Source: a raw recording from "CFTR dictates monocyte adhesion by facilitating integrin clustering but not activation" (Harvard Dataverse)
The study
The authors ask how CFTR, the chloride channel mutated in cystic fibrosis, bears on the adhesion of monocytes and on their integrins. The flow-chamber collection covers three experiment days, with or without the chemokine CCL2 and with 0, 10 or 50 µM CFTR inhibitor, so that cell behaviour under flow can be compared between conditions.

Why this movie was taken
It is one of several fields for the condition with CCL2 and no inhibitor. "Adherence" is the assay name, not a description of each cell. The authors' sheets label the run "5P10I10CCL2"; the paper describes a coating of P-selectin and ICAM-1. The monocyte source is not recorded for this assay. Single-panel transmitted light with DIC-like relief; nothing is fluorescent and integrins are not labelled. Dark bands at top or bottom appear to be channel walls. Flow runs right to left (inferred). 512 x 512 px, about 0.97 µm per pixel (inferred); 30 raw frames, 0.1 s apart (inferred), 0 to 2.9 s, with fixed contrast and no registration. Nothing is recorded as added during the movie. Shear stress and time since flow began are unknown; cell density differs between fields.

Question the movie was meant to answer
How do individual monocytes in this field behave under flow with CCL2 and no inhibitor, and do they all behave alike?

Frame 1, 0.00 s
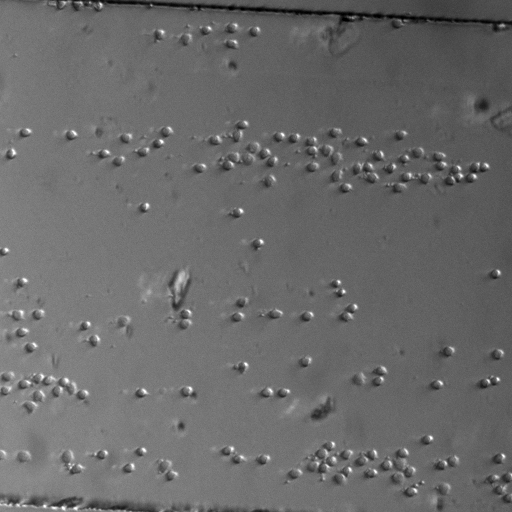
Monocytes are being held against, or carried along, a flow-chamber floor that stands in for inflamed endothelium. In such assays P-selectin binds PSGL-1 through fast, force-loaded bonds that slow cells into rolling. CCL2 acting on CCR2 then signals inside the cell to activate the integrins LFA-1 and Mac-1, which grip ICAM-1 and bring the cell to arrest. CFTR is uninhibited here, so this field shows baseline behaviour with chemokine, and the test is whether drag moves each cell over the next three seconds.

Well over a hundred cells already lie at or near the floor, so much of the capture probably preceded filming. Most are compact and round, about 10 µm across, with little sign of spreading; a minority look broader and flatter, as the greyer cell beside a pair in the close-up does, which may mean early spreading or a slightly different focal height. The cells gather in loose bands along the flow axis, perhaps because captured cells help tether later arrivals, though uneven coating or delivery would also do this. Several carry small beaded material on their inferred downstream side, possibly membrane protrusions, fragments or platelets. A single frame cannot separate arrested cells from slow rollers, and integrin state is not visible.

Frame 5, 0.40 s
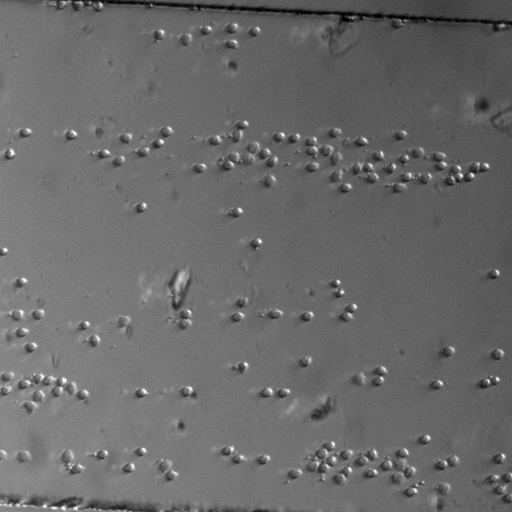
The monocytes are behaving in at least two ways. Most hold their positions against drag, including the group near the upper wall and nearly all of both dense bands, so their bonds balance the load for now. A minority, roughly a dozen, creep downstream. The fastest, a lone cell above the large debris, one in the lower-left cluster and one beside the lower-right band, advance 2 to 2.6 µm, near 6 µm/s on the inferred scale; others manage only 0.5 to 2 µm. Unattached cells set the contrast: one sweeping past mid-channel near 0.4 s blurs into a streak, travelling at more than 2 mm/s, several hundred times faster. The creepers are therefore bound, which fits rolling on P-selectin–PSGL-1 bonds that break at the rear as new ones form ahead.

The movers are mostly compact and round, while the broader cells stay put, as expected if integrin–ICAM-1 grip accompanies flattening. CCL2 is common to all, so the difference may reflect integrin activation, time since capture or local ligand density. Slow rolling or a brief pause could still pass for arrest over 0.4 s.

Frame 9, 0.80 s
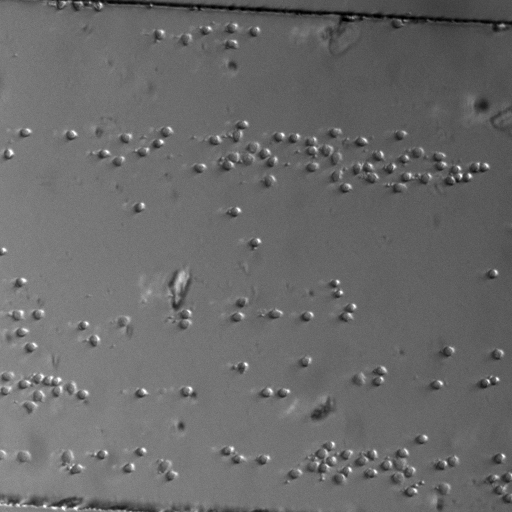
The same two behaviours persist, which strengthens the case that most of these monocytes are arrested: cells in the upper-wall group and nearly all of both dense bands have now held against drag for 0.8 s. The same small minority keeps creeping downstream in short advances. An unattached cell sweeps past mid-channel near 0.5 s at roughly 4 mm/s without tethering, and I see no detachment or new capture.

The movers do not share one speed. A compact cell in the lower-left cluster travels about 5 µm, near 12 µm/s, and closes up against a neighbour that stays put. At the upstream end of the upper band another roller has crept about 4 µm since the start and now touches a stationary cell. A lone cell beside the lower-right band advances nearly 3 µm. The lone cell above the debris, earlier among the fastest, covers only about 2 µm, and several isolated cells manage about 1 µm. Such variation fits rolling carried by few P-selectin–PSGL-1 bonds, where one longer-lived bond briefly brakes the cell. Growing integrin grip could also slow it, but one slower interval cannot show that. The two cells that met neighbours will test whether contact helps stop rollers.

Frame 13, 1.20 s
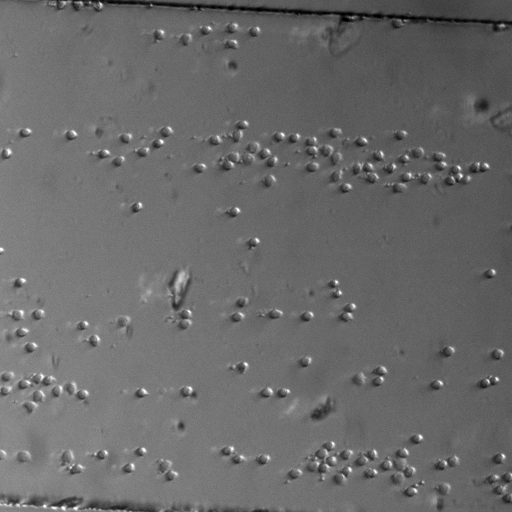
Two rolling monocytes lose their hold, and both do so just after closing on a stationary neighbour. In the lower-left cluster, roller and neighbour are still distinct at 0.9 s; by 1.0 s the roller is gone and a streak runs downstream from its place to the field edge, so it was freed into the flow. The neighbour keeps its position and shape. In the upper band, the roller touching the upstream member of a tight group dims and shifts sideways at 1.2 s, with a short streak extending downstream: it is breaking away during that exposure, and its neighbours hold. Contact may have overloaded each roller's few selectin bonds, blocked new bonds from forming ahead, or lifted the cell into faster fluid. Neither collision turned a roller into an arrested cell.

Elsewhere the minority keeps rolling. The lone cell beside the lower-right band covers nearly 5 µm, near 12 µm/s, and the one above the debris about 2.5 µm, so its earlier slowing was not progressive arrest. Most cells in the dense bands have now held for 1.2 s, consistent with integrin-supported arrest despite these losses beside them.

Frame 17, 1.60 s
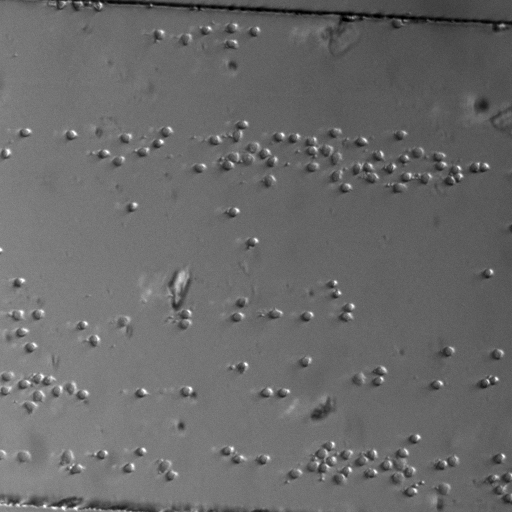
The monocyte that broke from the upper band is swept away, showing what happens when the last bonds fail. It is gone from its place at 1.3 s, its track runs some 300 µm downstream within that single 0.1 s exposure, near 3 mm/s, and it leaves the field by about 1.4 s without being recaptured. This cell had been rolling at about 5 µm/s, so its bonds had been slowing it several hundredfold. Flowing over a band of held cells and free ligand did not tether it again, perhaps because it had lifted beyond reach or passed too fast for new bonds to form. The cells it had touched stay put, so the loss does not count against the arrest of stationary cells.

The rollers trade pace. The cell above the large debris now leads with about 5 µm, near 12 µm/s, half of it in a lurch during the last 0.1 s, while the lone cell beside the lower-right band slows to about 2 µm. Several isolated cells advance about 1 µm. These opposite changes under shared flow suggest each cell's own bond turnover, rather than a change in overall drag, sets its speed. Most other monocytes, including the neighbour left by the earlier lower-left encounter, still hold.

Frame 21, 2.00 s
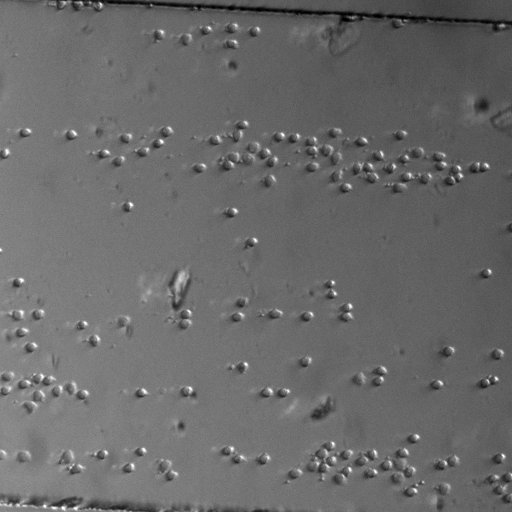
The rolling monocytes now show the jerkiness expected when only a few bonds carry the load. The lower member of a compact pair, upstream of the large debris, lurches almost 3 µm between 1.6 and 1.7 s, near 27 µm/s, adds about 1 µm in the next 0.1 s, then nearly stops. A selectin bond at its rear probably broke and another soon caught it; a stronger integrin bond could also brake it, but 0.2 s is too short to call arrest. Its upper partner and a lone cell below the upper band quicken more gently, to 2 to 2.5 µm, without a comparable jump, and the lone cell beside the lower-right band slows to roughly 1 µm, which argues against a field-wide flow surge.

The cell above the debris still covers about 4 µm, most of it early. A third monocyte probably lets go at 1.8 s: a cell that had been edging into view at the upstream corner near the lower wall disappears as a streak runs downstream from there. The upper-wall group and nearly all cells in both dense bands have held for 2 s, making stable, probably integrin-supported arrest more likely for most.

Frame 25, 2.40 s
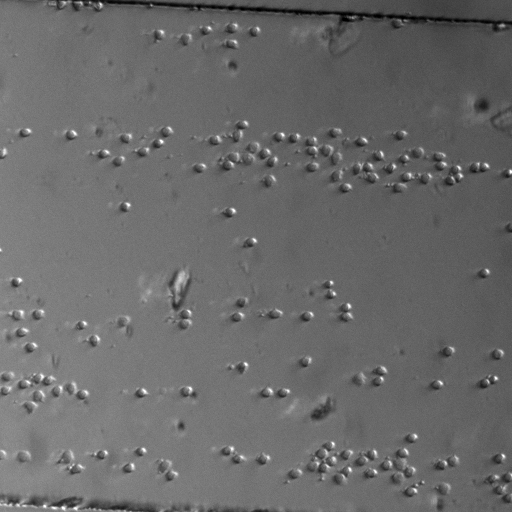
A monocyte now enters from upstream at the level of the upper band, already slowed, so it was probably tethered outside the field. Its body comes into view by about 2.1 to 2.2 s and is still beside the upstream edge at 2.4 s, whereas a freely carried cell crosses the whole field in under 0.2 s. It is therefore probably rolling on P-selectin. A second cell is creeping in at mid-channel, more slowly, with only its leading part in view. Rolling thus brings bound cells into the field, although neither has reached a neighbour.

The lower member of the compact pair, which lurched earlier, now moves only about 1 µm, so the brake has held without proving arrest. Its partner creeps about 1.5 µm. The lone cell beside the lower-right band picks up slightly to nearly 2 µm, again no sign of progressive arrest; the cell above the debris slows to nearly 3 µm. I see no loss, and most other monocytes still hold after 2.4 s.

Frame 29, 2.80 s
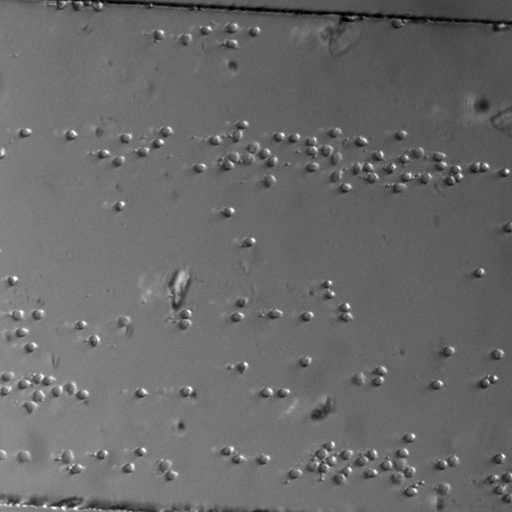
The three fastest rolling monocytes speed up together, while most cells still hold. The cell above the debris advances about 5.4 µm, near 13 µm/s, in small, slightly lengthening steps; a lone cell near the upstream edge at mid-channel covers nearly 5 µm and one near the downstream edge about 4.5 µm, each at least twice its previous pace. A slight rise in drag could contribute, but the lone cell beside the lower-right band stays near 2 µm and the compact pair and several isolated cells creep only about 1 µm, so the number and lifetime of each cell's bonds probably still set its pace. The newcomer at the upper band travels about 3 µm, near 8 µm/s, supporting selectin-mediated rolling.

Unattached cells continue to streak past without tethering, and I see no loss in this interval. Cells therefore do not behave alike: about nine in ten have held since the start, probably with integrin–ICAM-1 support, a minority roll or creep, and three attachments probably failed earlier. No followed fast roller clearly converts to lasting arrest, so CCL2 does not stop every cell on this timescale. This uninhibited field alone cannot show what CFTR contributes.

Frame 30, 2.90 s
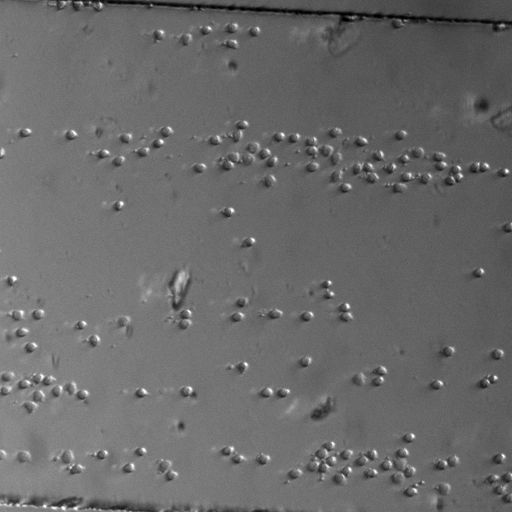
The rolling monocytes keep moving through the last 0.1 s, with no visible loss, capture or conversion to arrest. The cell above the large debris advances about 1 µm, close to its recent pace, so its P-selectin–PSGL-1 bonds are probably still turning over without a lasting brake. The roller near the downstream edge and the newcomer at the upper band also slip downstream by roughly 1 µm or less. Shifts this small cannot reveal a change in pace.

The upper-wall group, the lower-left cluster and nearly all of both dense bands stay put, so their adhesion still balances drag after 2.9 s. That fits integrin–ICAM-1 arrest: the two cells seen to break free after being followed were both already rolling, and no cell that had held still was seen to let go. Even so, three seconds of holding cannot exclude a long pause on selectin bonds. With CCL2 and uninhibited CFTR, arrest and rolling therefore coexist under the same flow.

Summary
Monocytes on this floor span rolling and arrest. In such assays, P-selectin–PSGL-1 bonds slow cells, and chemokine-activated β2 integrins then hold them on ICAM-1 (PMC13685610). At 0 s well over a hundred cells are already present, and about nine in ten stay within 1 µm of their starting place to 2.9 s, probably with integrin support. A dozen or more creep or roll: the cell above the large debris covers about 25 µm. Unattached cells streak past at roughly 3 to 4 mm/s, several hundred times faster, and none is seen to tether within the field.

Three attachments fail or probably fail. A roller in the lower-left cluster is freed by 1.0 s and one in the upper band at 1.2 s, each just after closing on a stationary neighbour that stays; their streaks run downstream, the second at about 3 mm/s. A third cell, mostly outside the field at the upstream corner near the lower wall, probably lets go at 1.8 s. Slow newcomers creep in at mid-channel from about 1 s and at the upper band from about 2.1 s. Rollers also begin to leave downstream.

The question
The monocytes do not all behave alike. With CCL2 and no inhibitor, most hold position, a minority creep or roll at up to about 13 µm/s with brief lurches near 25 µm/s, and a few detach. The movie answers the behavioural question clearly over three seconds. Comparing 0, 0.8, 1.6, 2.4 and 2.9 s shows steady rollers beside unmoved bands; 0.9 to 1.0 s and 1.1 to 1.3 s show the two clear losses.

It answers only partly whether cells are firmly arrested, because slow rolling or long pauses could pass for arrest and integrins are unlabelled. I see no clear lasting conversion from rolling to arrest. This field alone cannot isolate the effects of CCL2 or CFTR. Other fields from the same day suggest both matter: about 85 to 95% of cells hold in three fields with CCL2 and no inhibitor, against about 5 to 30% in two without CCL2 and about 30% in one with CCL2 and 50 µM inhibitor. Density and time under flow are not matched, so this is a lead, not a test.

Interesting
1. Rollers concentrate near mid-channel: all eight cells between the upper band and the debris level move, while the bands and wall groups mostly hold. Drag may be higher there, or the coating may contain less ICAM-1 or CCL2. I am fairly sure of the pattern and unsure of the cause. Bead velocimetry and ligand immunostaining would separate these explanations.

2. Both followed losses are rollers that had just met a stationary neighbour, and the neighbour stays each time. Contact may overload a few selectin bonds, or the roller may be pushed round or over its neighbour into faster flow; the upper-band cell shifts sideways as it goes. Two events make the cause tentative. High-speed imaging comparing detachment rates with and without contact would test it.

3. Several rollers move faster late: the cell above the debris goes from about 5.5 µm/s in the first 0.8 s to about 13 µm/s after 2.4 s, and two others, near the upstream and downstream edges, also accelerate. Bond loss or rising drag could explain this, but the cell beside the lower-right band slows from about 12 to 5 µm/s, so I have low confidence in a shared cause. Longer recordings with measured flow, plus PSGL-1 or integrin blockade, would help.

